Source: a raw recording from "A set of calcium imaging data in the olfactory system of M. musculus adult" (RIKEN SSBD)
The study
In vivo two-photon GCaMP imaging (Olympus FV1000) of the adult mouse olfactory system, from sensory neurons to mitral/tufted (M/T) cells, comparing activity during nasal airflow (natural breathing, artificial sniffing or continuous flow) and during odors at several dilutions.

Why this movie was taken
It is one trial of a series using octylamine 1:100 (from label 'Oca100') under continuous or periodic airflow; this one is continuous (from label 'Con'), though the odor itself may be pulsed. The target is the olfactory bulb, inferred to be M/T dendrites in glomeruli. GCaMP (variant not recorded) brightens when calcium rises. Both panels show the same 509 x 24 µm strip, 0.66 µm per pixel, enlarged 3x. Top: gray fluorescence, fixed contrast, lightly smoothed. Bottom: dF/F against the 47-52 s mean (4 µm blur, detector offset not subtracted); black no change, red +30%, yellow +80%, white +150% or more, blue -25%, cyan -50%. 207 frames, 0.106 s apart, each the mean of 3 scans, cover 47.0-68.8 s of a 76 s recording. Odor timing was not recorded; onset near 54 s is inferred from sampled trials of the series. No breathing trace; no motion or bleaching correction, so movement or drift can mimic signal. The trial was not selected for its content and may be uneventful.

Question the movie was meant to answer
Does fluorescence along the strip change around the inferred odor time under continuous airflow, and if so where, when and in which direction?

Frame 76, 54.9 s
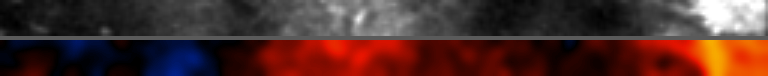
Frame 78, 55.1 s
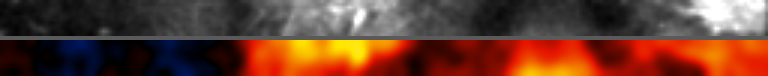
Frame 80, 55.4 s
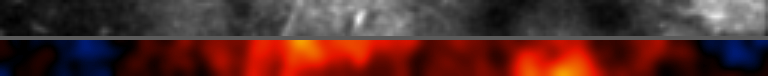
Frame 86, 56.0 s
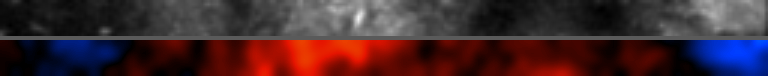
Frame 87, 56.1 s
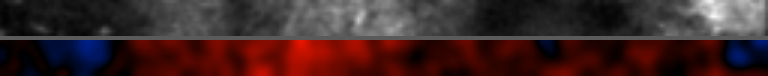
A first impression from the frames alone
A continuous-airflow trial contains a 0.6 s calcium cycle that exists only in the inferred odor window. Before odor the M/T tufts of this glomerulus show no regular rhythm. From about 55.0 to 60.4 s GCaMP peaks ten times at about 0.6 s intervals, then misses the next beat. The period equals the artificial sniff of the periodic-airflow trials, yet the label says the air is continuous. Pulsed odor within steady flow is the simplest reading, and the cycle would then isolate chemical drive from mechanical drive. A small pressure pulse from the odor valve, or an intrinsic bulb rhythm started by odor, would give the same trace. Mechanical pulses matter because sensory neurons respond to pressure, so this decides what the trial actually tests.

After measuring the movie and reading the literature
Steady air, but the odor arrives in pulses
In both recordings labelled as steady airflow, a smell made one spot in the mouse olfactory bulb pulse ten times at a regular 0.6 s beat, most likely because the odor was delivered in timed puffs, although the valve itself was never recorded.

Mitral and tufted cells of the mouse bulb are driven through the nose by odor and by the pressure of moving air. A continuous-airflow trial is meant to remove the second. What cannot be tested here comes first: there is no valve log, pressure trace, odor sensor or blank-vial trial, so the cause of the cycle is inferred.

The cycle itself is seen. The brightest glomerulus peaks ten times from 55.03 to 60.40 s, then skips a beat and is suppressed. Jitter around a straight clock is 6-9 ms. It appears in 2 of 2 continuous trials, and before and after odor it is at noise level, while the same fit finds the sniff rhythm in 2 of 2 periodic trials.

Its period, 0.595-0.597 s, equals that of the clean sniffs in the periodic trials, and those trials show ten odor-enlarged peaks in the same window. Low jitter, a fixed count and the apparatus's own period point to an external clock. The two trials' alignment does not help, because a rhythm started by odor would align as well.

Chemical or pressure pulses? The bright glomerulus cannot say: its cycle is as large as its clean-sniff response. The neighbours can. Region 400-480 follows clean sniffs at 0.23 but the continuous-trial cycle at 0.07, 0.25 s out of step, in both trials. Across 8 regions the clean-sniff map explains 10% and 5% of the cycle, against 99% when applied to the other periodic trial. One measurement is less favourable: over three regions alone it explains 38% in Oca13. Pressure is therefore unlikely to be the main drive, but a small part remains possible.

Could processing have made it? The displayed strip averages three scans, which could fold a heartbeat near 7.8 Hz to this period at a fifth of its size, but this would not begin and end with odor. Clipping affects only the first peak. Opposite phases within one strip exclude a common gain change. The excerpt ends at 68.8 s, well after the cycle.

So the observation is confirmed, and is broader than one glomerulus. The first reader's simplest reading, pulsed odor in steady flow, is favoured at about 80%; the claim that the cycle isolates chemical drive is not proven. M/T cells following odor pulses under constant flow are published (PMC9145232), and steady clean air is known to give no rhythm in rats (PMC3027679). What may be left is the out-of-step phases, in one strip and one odor, and the likely source, Iwata et al. 2017, could not be read.

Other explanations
1. Pressure pulses from the odor valve as the main drive: about 10%. For: cycle size in the bright glomerulus (0.19-0.20) matches clean sniffs (0.21-0.23). Against: regions 240-300, 290-400 and 400-480 follow clean sniffs at 0.18-0.23 but the Con cycle at 0.03-0.09, and 400-480 is out of step in 2 of 2 Con trials. A pulse of different shape need not reproduce the sniff map, and a weak pressure part (sniff-map gain 0.08-0.20) is not excluded.
2. Intrinsic bulb rhythm started by odor: about 4%. For: an odor-reset rhythm would also align between trials, so alignment does not count against it. Against: jitter of 6-9 ms, exactly ten beats in both trials, and a period equal to the apparatus's own.
3. Residual periodic airflow throughout Con: about 2%. Against: bright glomerulus 0.005 and 0.011, and 400-480 0.008 and 0.013, before odor, against 0.21-0.23 in Per.
4. Breathing or heartbeat: about 2%. Averaging 3 scans could fold a 7.8 Hz heartbeat to 1.66 Hz at 0.20 of its size, but that would not start and stop with odor.
5. Motion, display or other artefact: about 2%. Against: opposite phases within one strip, small shifts, no duplicate frames.

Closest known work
PMC9145232 (passages read), the nearest: mouse M/T cells follow odor pulses of 2-20 Hz while blank valves hold airflow constant, with blank trials for residual flow. Same: M/T activity following pulsed odor. Differs: breathing mice, electrophysiology. Left as new after it: only the out-of-step phases of neighbouring glomeruli at 0.6 s in steady flow, possibly already in the unread source paper.
PMC3027679 (passages read): in doubly cannulated rats continuous clean airflow gives no slow LFP rhythm, whereas breathing-like airflow does. Same as the quiet pre-odor Con period. Differs: rat LFP and units; no pulsed odor in steady flow in the passages read.
PMC7378796 (passages read): respiration locking of sensory and M/T neurons; cites Iwata 2017. No continuous-flow odor pulses in the passages read.
PMC8127944 (passages read): M/T calcium signals correlate with odor plumes; natural plumes, no airflow dissociation.
PMC13304163 (passages read): clean-air catch trials exclude valve cues in pulse counting; behaviour, sensory neurons, cortex.
PMC12506969 (passages read): airflow discrimination; loosely related.
PMC6597857 (abstract opening only) and PMC3398873 (abstract opening only): artificial inhalation or simulated airflow with imaging; not opened.

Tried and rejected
Hidden 0.6 s airflow rhythm before odor in Con: not found in the bright glomerulus or in 400-480, while the same fit finds it in 2 of 2 Per trials. Clean-sniff map as the explanation: 5-10% of power over 8 regions, but 38% over three regions in Oca13. Alignment between the two Con trials as evidence against an odor-started rhythm: dropped, because such a rhythm would align too. y shift in the 380-480 patch (SD 0.58 in Con, 1.35 in Per): unreliable because the patch is smooth; not used, so vertical motion there is not measured well. Phases in 240-400 under Con: weak (R2 0.15-0.39), not relied on. Open copy of the source paper: not found.

